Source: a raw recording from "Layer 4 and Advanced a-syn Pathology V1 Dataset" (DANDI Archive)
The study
Alpha-synuclein preformed fibrils, which seed Lewy-like aggregates, were injected into mouse primary visual cortex (V1), and neuronal calcium was imaged there in living mice: layer 4 at 3-6 months after injection, and Thy1-jRGECO1a mice at 11-13 months.

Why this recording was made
It is one of many, collected to follow V1 activity at an advanced stage after injection. It is a spontaneous activity run from Thy1-jRGECO1a mouse 1218 at 12 months; the file does not say whether this mouse got fibrils or was a control. Two-photon imaging of jRGECO1a, a red calcium indicator in excitatory neurons that brightens when they fire; it does not label aggregates. Left: fluorescence, fixed contrast. Right: same field, dF/F above each pixel's 30th percentile in this clip, 0% (black) to +26% (white); fine speckle is noise, embossed edges are tissue motion. Raw rate 10 Hz, 4 frames averaged, so 0.4 s per frame; 150 frames, 0-59.6 s, an excerpt (raw frames 1284-1883 of 3000). Rigidly aligned, smoothed in time and space; bleaching not corrected. Scale and depth not given; orientation may be rotated or mirrored. The clip was not chosen for its content and may be uneventful.

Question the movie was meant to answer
Without a stated stimulus, does calcium fluorescence change in this field, and if so where, when and how synchronously?

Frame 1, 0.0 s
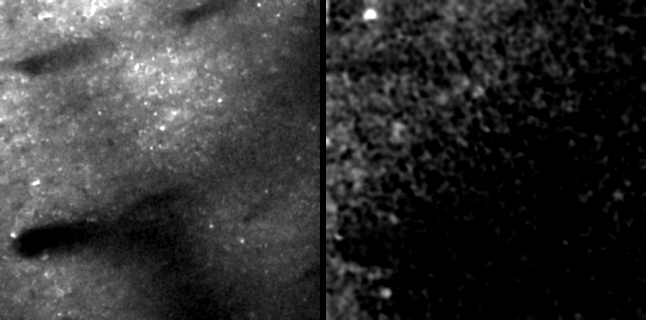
Excitatory neurons in the visual cortex of an awake-or-resting mouse (its state is not given) carry jRGECO1a here, so each burst of spikes should open voltage-gated calcium channels and briefly brighten the cell. Pyramidal cell bodies, some visible as small rings because the indicator is largely kept out of the nucleus, sit in a haze of neuropil, the mesh of dendrites and axons that reports pooled local activity. Blood vessels, probably lying above the imaging plane, absorb light and leave the elongated dark shadows, where activity would be hard to detect. Some fixed bright puncta may be indicator trapped in lysosomes, known for jRGECO1a, or age-related lipofuscin; they are not evidence of alpha-synuclein aggregates.

With no stated stimulus, the run probes how recurrent cortical and thalamic input drives firing by itself, and whether cells fire alone or together.

At this moment activity looks sparse. One compact, probably soma-sized source is strongly above its baseline, and a weaker one lies beyond the largest vessel shadow. The neuropil is mildly raised on the brighter-labelled side and near baseline elsewhere, which could be shared low-level input, but slow drift, uncorrected bleaching or tissue movement could do the same. One frame cannot separate these.

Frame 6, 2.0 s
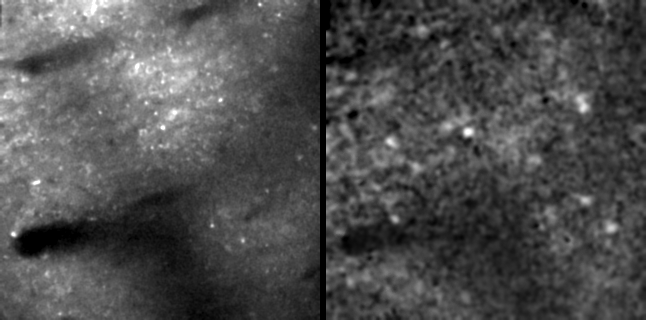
The cortical network hands over from a fading one-sided haze to a shared upswing. The first active source, near the field's edge, fades by 1.2 s. Two others peak in turn, at 0.4 and 0.8 s, and dim within about a second, plausible for calcium being cleared after short bursts in cells firing separately. By 1.2 s neuropil is near baseline on the brighter-labelled side but already rising on the dimmer far side, by about 5% at its edge. The rise is present everywhere at 1.6 s, still strongest there, and field-wide and strong at 2.0 s, when several scattered compact sources stand out.

A common recurrent or thalamic drive, perhaps with a change in arousal, would explain this: many dendrites and axons load calcium together while few somata fire strongly, and the far side is engaged slightly earlier. The dark spots beside stable puncta show that the tissue has also shifted, so some compact sources may not be activity. The earlier one-sided haze faded within a second, too fast for bleaching to be its main cause.

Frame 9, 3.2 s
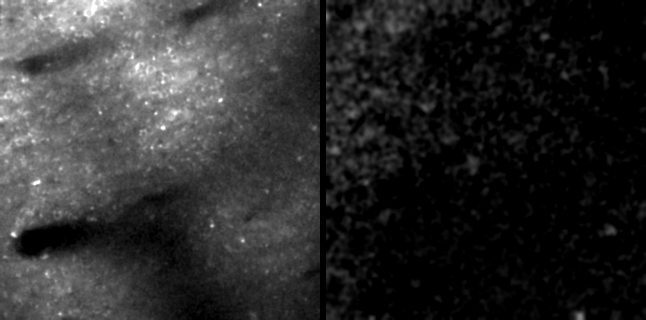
The shared upswing peaks and then collapses: neuropil across the field is most raised at 2.4 s, about 13% above baseline, has partly fallen by 2.8 s, and is at or below baseline over most of the field at 3.2 s. Within this event, probable cell bodies follow their own timing. The strongest source at 2.0 s dims by 2.4 s and is lost by 2.8 s, while a neighbour and others farther out peak around 2.4 s. A few remain faintly visible at 3.2 s. This fits neurons joining a common drive but firing at moments staggered by a few hundred milliseconds, then quieting as excitation lapses and calcium is cleared.

The last step is fast, with a half-time near 0.2 s, but jRGECO1a can follow it: in V1 of Thy1-jRGECO1a mice the signal halves in about 0.11-0.18 s after activity ends [PMC6181368]. Firing that stops almost together would therefore be enough. Fixed bright puncta keep their contrast through the fall, which argues against a focus shift or a general loss of light as the main cause. Only the brighter-labelled side stays mildly raised.

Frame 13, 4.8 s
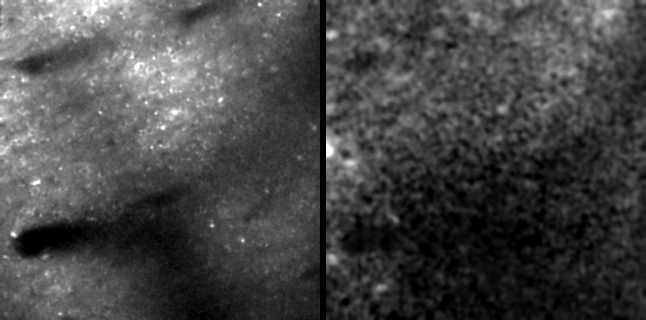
The network sits in a lull until 4.0 s, then begins a second shared upswing. Neuropil is at its quietest at 3.6 s and stays low through 4.0 s. It then rises at 4.4 s on the brighter-labelled side and in the adjoining tissue away from the largest vessel, and further at 4.8 s, when tissue beyond that vessel is also weakly raised. Many dendrites and axons are probably loading calcium again under common drive, as excitability recovers or arousal changes.

Few cell bodies stand out. A source at the field's edge appears at 4.4 s and becomes the strongest at 4.8 s, with a weaker neighbour, so those cells may have fired bursts, though edge signals are prone to registration error.

The uneven rise could be a travelling wave, unequal input, or a focus or blood-related change in light. The stable puncta show no obvious defocus, and a lull lasting several frames makes a momentary movement less likely to explain all of the earlier drop. Two upswings do not establish a rhythm.

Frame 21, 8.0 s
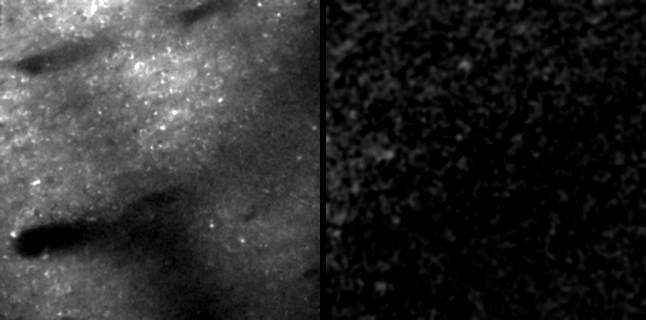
The second shared upswing crests near 5.2 s and then winds down over more than two seconds. At its crest neuropil is raised most through the tissue away from the largest vessel, strongest toward a far corner. By 6.0 s it is clearly lower, by 6.8 s what remains lies mainly on the brighter-labelled side, and after a slight rebound at 7.2 s it is near or below baseline almost everywhere at 8.0 s. This is slower than jRGECO1a decay alone would give, so the shared input is probably tapering, unlike the abrupt fall near 3 s. Stable puncta argue against a large focus shift, but a slow blood-related change in light could contribute.

Different neurons join at different times. The edge source weakens after 4.8 s while one in the far corner peaks at 5.2-5.6 s. By 6.0 s that one is gone and several scattered, probably soma-sized sources are bright; one of these, isolated near the opposite edge, is nearly lost by 6.8 s. Another is bright at 5.6-6.0 s, dims, then brightens again from 7.2 s and holds at 7.6 s as the neuropil falls, suggesting a second burst only loosely tied to the shared drive.

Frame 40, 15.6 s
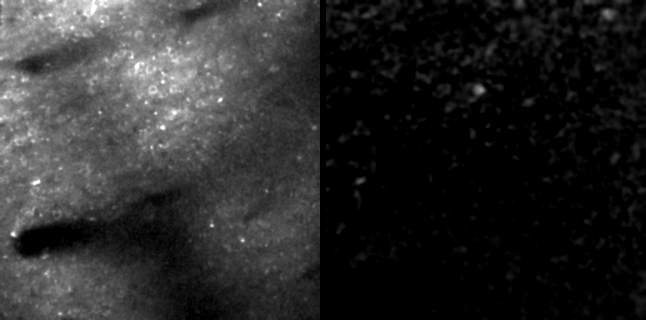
The network goes through three modest shared upswings, none reaching half the size of the first. Neuropil rises over most of the field to about 5% at 9.2-9.6 s, subsides by 10.4 s, rises again more weakly at 11.2 s, mostly away from the largest vessel, and is near or below baseline from 12.0 to 13.2 s. It is raised again at 14.4 s, most on the brighter-labelled side and beyond the largest vessel, and is low by 15.2 s. The different patterns suggest that common drive recruits the local circuit unevenly each time, at no regular interval so far.

Individual neurons are not locked to these events. Two compact, probable somata flare at 8.8 s, before the first rise has crested. At 10.4 s a few scattered sources outlast the neuropil. One ring-shaped cell body, already raised at 14.4 s, peaks at 15.2 s with its surroundings quiet and is still bright at 15.6 s, so it probably kept firing, or fired again, after the shared drive lapsed.

The elongated spot at 13.2 and 15.6 s coincides with a fixed bright punctum and is probably movement.

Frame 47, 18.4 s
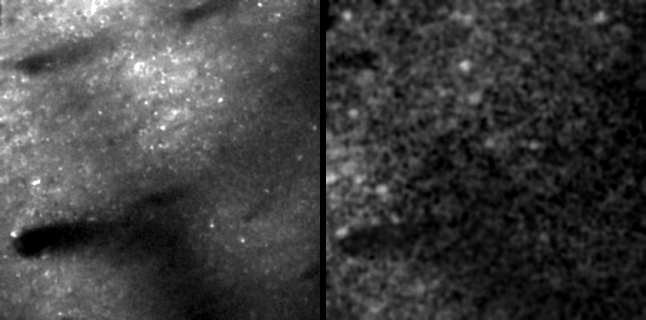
The network falls into one of its deepest lulls and then begins another shared upswing. A faint rise at 16.0-16.4 s, more noticeable away from the brighter-labelled side, is gone by 16.8 s. That rise is too weak and brief to count as an event, and a slight light or focus change could explain it. The ring-shaped cell also fades, while a corner source, probably a soma, brightens at 16.4 s and briefly outlasts the haze.

Activity returns locally first. At 17.6 s, weak sources appear in the densely labelled patch and in a separate group near the field's edge. By 18.0 s both are stronger and the surrounding neuropil is rising; by 18.4 s the rise spans most of the field and more probable somata have joined. Small groups of cells may be helping ignite the recurrent network, or simply receiving the common drive earliest or most strongly. Fixed puncta stay about as sharp and bright while the neuropil around them changes, which favours calcium over a focus or light change. The dark vessel shadow is no test of this, because its pixels are too dim to report a change.

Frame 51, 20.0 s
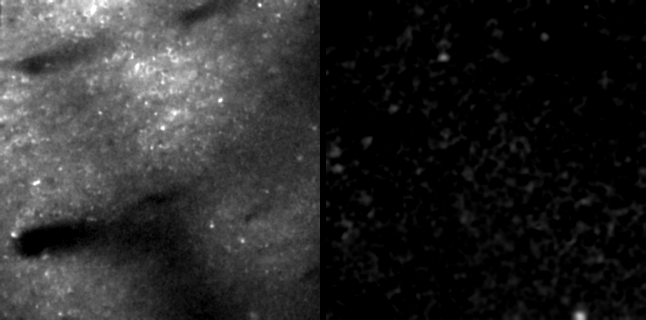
The shared upswing spreads, recruits many neurons in sequence, then collapses. Neuropil on the brighter-labelled side crests near 18.8 s, while the dimmer far side beyond the largest vessel is still climbing then and crests at 19.2 s, about one frame later. At 18.8 s one probable soma near the brighter-labelled edge dominates; by 19.2 s it has dimmed and many others stand out, including several on the far side. Several of these outlast the neuropil at 19.6 s, suggesting later bursts or slower calcium clearance in individual cells. An adjacent pair follows this course, with one member still visible at 20.0 s, while a source at the opposite edge keeps brightening, so that cell probably fires late.

The fall is graded in the same order: at 19.6 s the first side is nearly at baseline while the far side is still well raised, and by 20.0 s the faint residue lies there. That fits activity travelling across the tissue, or a delayed local response. The fall takes two frames, slow enough for jRGECO1a to follow without any loss of focus or light.

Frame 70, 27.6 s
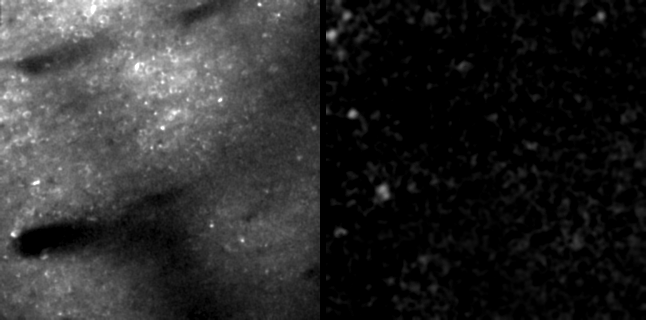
The network alternates between deep lulls and shared upswings, with different tissue leading each time. The late-firing source at the edge is gone by 21.2 s, when nearly the whole field is at baseline. At 22.4 s neuropil is raised broadly, with a cluster of sources, several probably somata, in the brighter-labelled tissue beside the largest vessel. It dips only partly by 23.2 s, then rises higher at 23.6 s, now strongest on the dimmer far side, where corner sources also flare. This could be one event shifting across the cortex or two overlapping ones. It is over by 24.4 s. After a lull at 24.8-25.2 s, another broad rise peaks at 26.0 s, strongest away from the largest vessel, and has largely faded by 27.2 s.

Some neurons are re-recruited. One source in the 22.4 s cluster is active again at 26.0 s and outlasts the haze at 27.6 s. Another, which dominated at 18.8 s, is bright at 22.4 s and again from 27.2 s, when the shared drive has lapsed. These cells probably have stronger inputs or higher excitability. The sharp spot at 24.0 s sits on a fixed punctum, so movement is likelier than firing.

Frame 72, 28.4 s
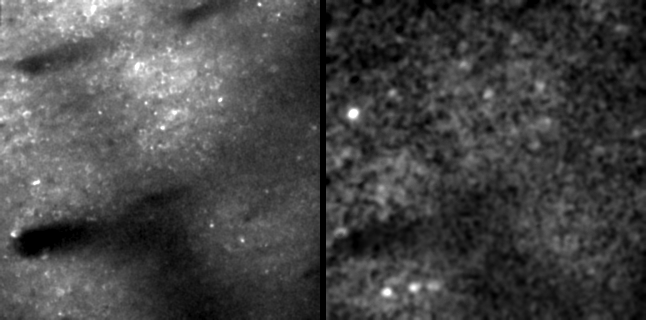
The network leaves its brief lull and begins another shared upswing, a little over 2 s after the last one peaked. Neuropil lifts weakly at 28.0 s, mainly in the centre and on the dimmer far side, and further at 28.4 s, when the tissue flanking the largest vessel is among the most raised. This fits dendrites and axons loading calcium under returning common drive.

Neurons enter on different schedules. The probable soma near the brighter-labelled edge that also fired at 18.8 and 22.4 s, already active during the lull, brightens further and dominates by 28.4 s, so it probably keeps firing as the common drive returns. Three neighbouring sources beyond the vessel emerge together, faint at 28.0 s and strong at 28.4 s, which suggests shared local input. One of them lies where a source was active at 0.0 s, so that cell has been recruited before. Meanwhile, the re-recruited cluster source fades into the rising haze and the corner sources disappear, so those cells' earlier bursts are probably ending as others join.

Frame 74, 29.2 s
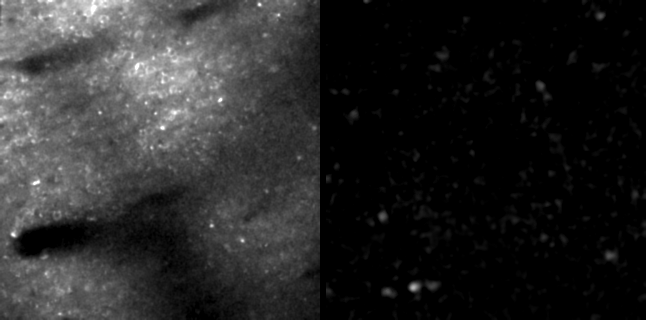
This shared upswing proves short. Neuropil peaks near 28.4 s, is partly lower at 28.8 s, and is at or below baseline almost everywhere by 29.2 s. Recurrent excitation has probably lapsed, through inhibition or fading input, and almost at once in vessel-flanking and distant tissue. The half-time of the last step, about 0.2 s, is within reach of jRGECO1a in Thy1 mice, and fixed puncta do not lose contrast, so the drop needs no focus or light change to explain it.

Individual neurons follow different courses, which a uniform loss of light would not produce. The dominant probable soma near the brighter-labelled edge fades to a trace over 0.8 s, so its long burst has probably ended. The three neighbours beyond the vessel, which emerged together, now separate: the middle one stays brightest while the other two dim, suggesting shared onset but different later firing or calcium clearance. A ring-shaped cell beside the vessel appears at 28.8 s and persists at 29.2 s, as does a weak source on the far side, so these probably joined late.

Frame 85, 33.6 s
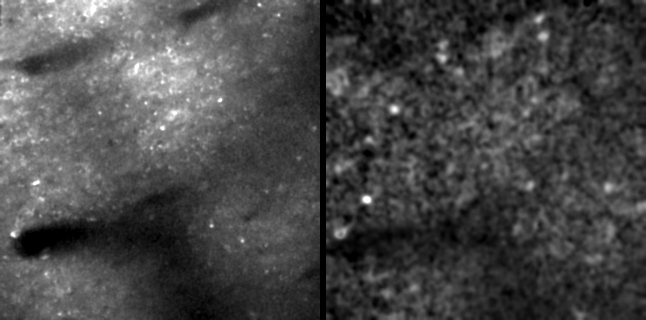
The network produces two shared upswings that differ in scale: a modest one preceded by one active cell, then a strong one across the field. At 30.0 s it is almost silent except for one probable soma above the largest vessel. That cell is brightest at 30.4-30.8 s, within a small cluster of sources, while neuropil rises mildly and almost evenly over the field, to about 4% at 30.8 s. The early cell may be especially excitable, but one precedent does not show that it triggered the event, and the even rise suggests drive shared by the whole field. The cell has dimmed by 31.2 s and is lost by 31.6 s, while the haze ebbs slowly until 32.4 s.

Neuropil then rises sharply between 32.8 and 33.6 s on both sides of the vessel. The earlier cluster is no longer prominent. Two other probable somata dominate, so a different subset is firing strongly under broader drive. The ring at the vessel's end surrounds a fixed punctum, so it could reflect movement or defocus rather than firing.

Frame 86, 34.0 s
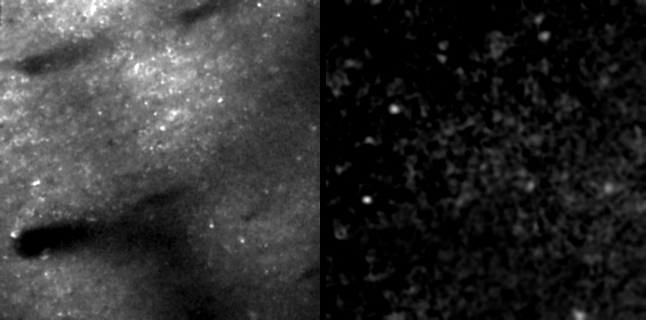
The shared upswing collapses within one 0.4 s frame, while the cells that fired strongly keep their calcium. Neuropil drops to baseline across most of the brighter-labelled tissue, but a weak haze remains in the centre and on the dimmer far side, much as it did at 20.0 s. This repeat fits drive that ends later there, perhaps activity moving across the cortex. The drop is fast but not faster than jRGECO1a in Thy1 mice can follow, so firing that stops almost together could account for it.

The two dominant probable somata stay far above their near-silent surroundings: one is undiminished and the other loses about a third of its excess. Since they and the neuropil share the same light and focus, this contrast is good evidence that the collapse is a change in activity. Several weaker sources persist too, and one at the field's lower edge brightens against the falling haze, probably a late burst. It lies where the late-firing cell of 20.0 s was. The ring at the vessel's end fades, which still does not separate firing from movement.

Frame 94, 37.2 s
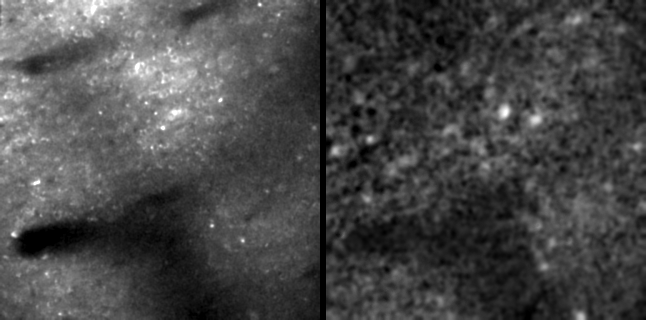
The network drops into a near-total lull at 34.4 s, then produces two more shared upswings about two seconds apart. The two formerly dominant somata fade over the next frames: each has lost about half or more of its excess over its surroundings at 34.4 s and leaves a small residue at 34.8 s, as expected when bursts end and calcium is cleared. Neuropil is raised broadly at 35.2-35.6 s and falls by 36.0 s. It is patchy and stronger on the far side at 36.8 s, then much higher across the field at 37.2 s.

Two neighbouring probable somata in and beside the densely labelled patch join both events. One leads at 35.2 s, the other catches up at 35.6 s, both nearly fade, then they reappear together at 36.8 s and brighten strongly. They probably share input, though not identical firing. A third neighbour, active in the first event, is only weak in the second. The lower-edge source stays active from 34.0 to 37.2 s and outlasts both lulls, suggesting prolonged or repeated bursts, although edge registration error and slight movement remain possible.

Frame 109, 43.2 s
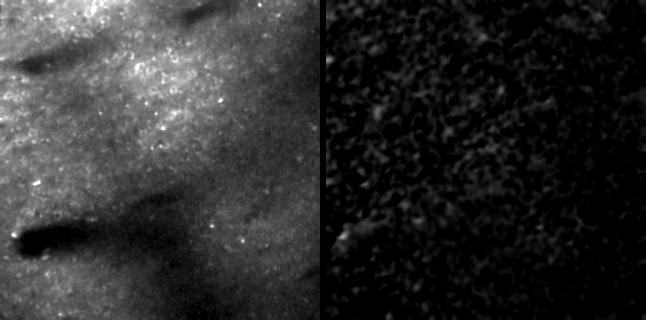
The network finishes one strong upswing and makes three more of growing size. Neuropil crests at 37.6 s and falls to a partial lull by 38.4-38.8 s. At 39.2-39.6 s it rises modestly on the brighter-labelled side, including the tissue just below the largest vessel there, while the far side stays lower. It dips at 40.0 s, rises at 40.8 s over the whole field, most in a far upper corner, and then rises strongly and evenly at 42.4 s before falling near baseline by 43.2 s. Successive drives thus favour one side, then the other, then everything.

Single neurons again follow their own schedules. A source at the brighter-labelled edge, just emerging at 37.2 s, peaks at 37.6-38.0 s and stays bright at 38.4-38.8 s with its surroundings quieter, so its burst outlasts the shared drive that accompanied it. As it dims, a close neighbour that fired at 0.8 s brightens at 39.2 s and peaks at 39.6 s. The earlier pair is no longer prominent; another probable soma in the dense patch, active at 39.2-40.0 s, is recruited again at 42.4 s.

The crescent at the vessel's end and the embossed texture at 42.4-43.2 s indicate movement, but fixed puncta hold their contrast, so most of the last rise is probably calcium.

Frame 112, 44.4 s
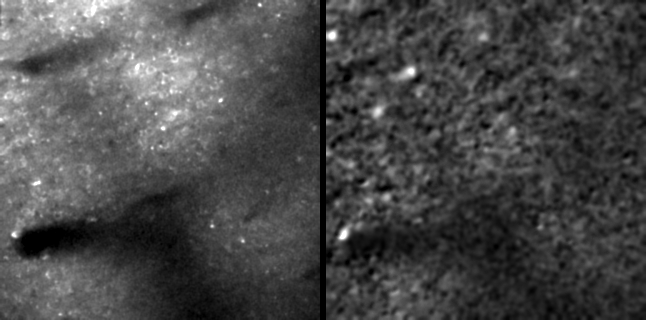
The network falls into a brief lull at 43.6 s, then starts another shared upswing about 2 s after the last strong one. Neuropil rises weakly on both sides of the field at 44.0 s and clearly and rather evenly by 44.4 s. That fits dendrites and axons loading calcium under returning common drive, although continuing slight movement adds texture.

A few neurons are recruited much more strongly than their surroundings. Two probable somata on the brighter-labelled side, barely detectable at 43.6 s, are faint at 44.0 s and jump together by 44.4 s, as does a source at the nearby edge. They probably share input. One has an elongated extension, perhaps a proximal dendrite or an overlapping neighbour. The other was already weakly raised at 43.2 s, so residual calcium or low firing may have carried through the lull; it had also fired at 39.6 s.

The strengthening spot at the vessel's end sits on a fixed punctum and is more likely movement.

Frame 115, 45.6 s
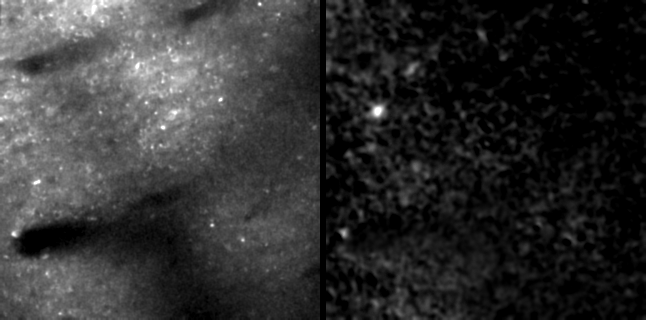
The shared upswing ends about a second after it began, while one strongly recruited neuron stays active. Neuropil is somewhat lower at 44.8 s, falls to less than half its peak by 45.2 s and a little further by 45.6 s. Recurrent drive has probably lapsed; the fall is no faster than jRGECO1a in Thy1 mice can follow.

The two probable somata that rose together now part. The one with the extension dims through 45.2 s and is nearly lost at 45.6 s, and the edge source is gone by 45.2 s. The other brightens at 44.8 s and stays bright as its surroundings go quiet, so it probably keeps firing; uniform light loss cannot explain that.

Residual haze lies on the brighter-labelled side and below the largest vessel, while the upper far side empties first. That reverses the pattern at 20.0 and 34.0 s, weakening any idea of a fixed direction of travel.

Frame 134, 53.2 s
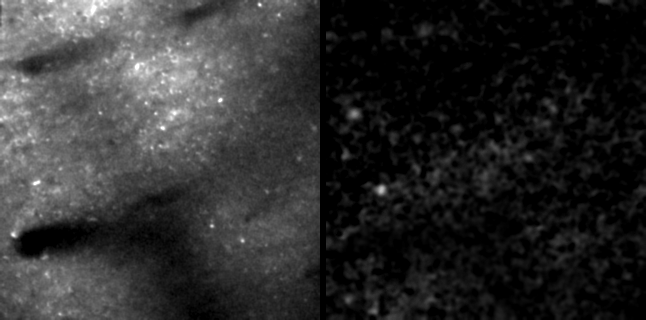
The network produces one prolonged shared upswing, then mostly weak, scattered activity. Neuropil starts rising below the largest vessel at 46.4-46.8 s, spreads into the far side, and crests at 48.0-48.4 s without falling in between, so this is one event that shifts and lasts over 2 s. Throughout it is strongest below the vessel and toward the lower far side. It is low by 49.2 s. A weaker rise at 50.0-50.8 s, again sparing the upper field, and a fainter one near 52 s have largely subsided by 53.2 s, so common drive probably recruited only part of the circuit.

The neuron that outlasted the previous upswing is still strongly raised at 46.8 s but almost lost by 47.6 s, while neuropil is still climbing, so its burst ends independently of the shared drive. A probable soma below the vessel, the middle one of the 28.4 s trio, is active at 46.8 s and reappears at 52.0 s without either neighbour prominent. Another above the vessel is brightest at 50.4 s, weakens, then is nearly as bright at 53.2 s amid quiet surroundings, suggesting renewed firing.

The thin crescent along the vessel is probably movement or a small diameter change, not firing.

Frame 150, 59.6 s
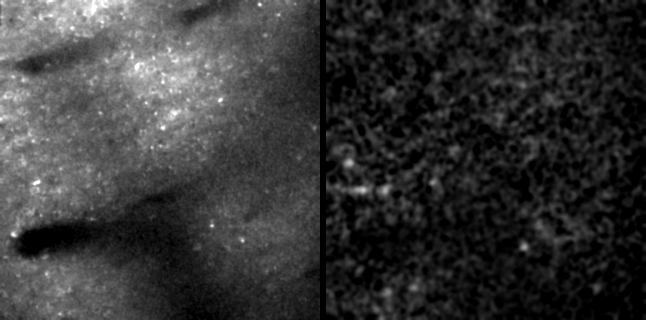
The network makes a weak one-sided upswing, sinks into a lull, and then rises again from a local start until the whole field is active. At 53.6 s neuropil is raised mainly on the brighter-labelled side and below the largest vessel, while two probable somata near the edge flare at 53.6-54.0 s. The soma above the vessel is quiet by 54.4 s, and neuropil is near baseline almost everywhere at 55.2 s. At 56.4 s only tissue below the vessel is weakly raised. By 57.6 s this patch is the most active as neuropil rises through the brighter-labelled side, while the upper far side stays low. By 58.8-59.2 s the rise has spread over the whole field, to about 4-5%, and it is still raised at 59.6 s, so local activity probably preceded a modest shared drive.

One probable soma in the patch, the cell active at 0.0 and 28.4 s, is the strongest source at 57.6-58.0 s and fades to a trace by 59.6 s. One of the pair near the edge is active again from 55.6 s, in the lull, and brightens with the upswing; it is the same cell that dominated at 18.8 and 28.4 s, as expected of an especially excitable neuron.

The straight streak at 59.6 s lies beside a fixed punctum and is probably movement, so the spot at its end cannot confirm that the soma above the vessel fired again.

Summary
Excitatory V1 neurons alternate between shared drive and quiet, and individual cells fire partly on their own schedules. Neuropil calcium rose together over much of the field about twenty times in the minute, usually for one to two seconds and by about 3-13%. Strong examples are 2.4, 5.2, 19.2, 28.4, 33.6, 37.6, 42.4 and 44.4 s. Lulls came between, deepest at 17.2, 20.8, 24.8, 29.6 and 34.4 s, at no fixed interval. Recurrent excitation or thalamic and arousal-linked input could load many dendrites and axons at once, and inhibition or fading input could end it; the movie separates none of these.

Some events were one-sided, at 39.2, 46.8 and 57.6 s. Few probable somata fired strongly in each, staggered by a few hundred milliseconds, and some stayed active in lulls (15.6, 45.6, 53.2 s). The fast collapses, with half-times of about 0.2-0.3 s, are within reach of jRGECO1a, which halves in about 0.11-0.18 s in V1 of Thy1 mice [PMC6181368].

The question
Largely answered. Calcium fluorescence does change without a stated stimulus. Neuropil changes are synchronous across the field within one 0.4 s frame on average, with no consistent leading side, but single events differ: the far side crested a frame late at 19.2 s, and the residual haze lay there at 20.0 s and on the opposite side at 45.6 s. Probable somata are only loosely synchronous: three neighbours emerged together at 28.4 s, then diverged by 29.2 s, whereas one ring-shaped cell stood out alone at 15.2-15.6 s. Fixed puncta kept nearly constant contrast while the neuropil around them rose and fell, which argues against focus or light changes as the main cause. Blood-related changes measured with calcium-insensitive GFP in V1 were only about 1% at locomotion onset [PMC12119086], so they may contribute to the weakest rises. Spike timing, behavioural state and any effect of fibrils cannot be read here.

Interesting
1. Certain cells are recruited repeatedly. A probable soma near the brighter-labelled edge fires strongly at 8.8, 18.8, 22.4, 28.0, 53.6 and 57.2 s. One below the largest vessel fires at 0.0, 28.4 and 57.6 s; its neighbour joins at 28.4 s but fires without it at 22.4, 42.4, 46.8 and 52.0 s, so they are not a fixed ensemble. Fairly high confidence for re-recruitment, low for ensembles; test by segmenting cells over all 3000 raw frames and comparing co-activation with time-shuffled traces.

2. Some neurons outlast or ignore the shared drive, such as the cell still bright at 45.6 s. They may be more excitable, or clear calcium slowly, perhaps with age or pathology. Moderate for the decoupling, low for the cause; test with neuropil-subtracted traces, targeted recordings, and known fibril and control mice with later phospho-synuclein staining.

3. Upswings begin and end in different places, which could mean varying sources of input rather than one fixed wave. Moderate confidence; test with faster, wider-field imaging, a calcium-independent reference channel, and pupil and running records.

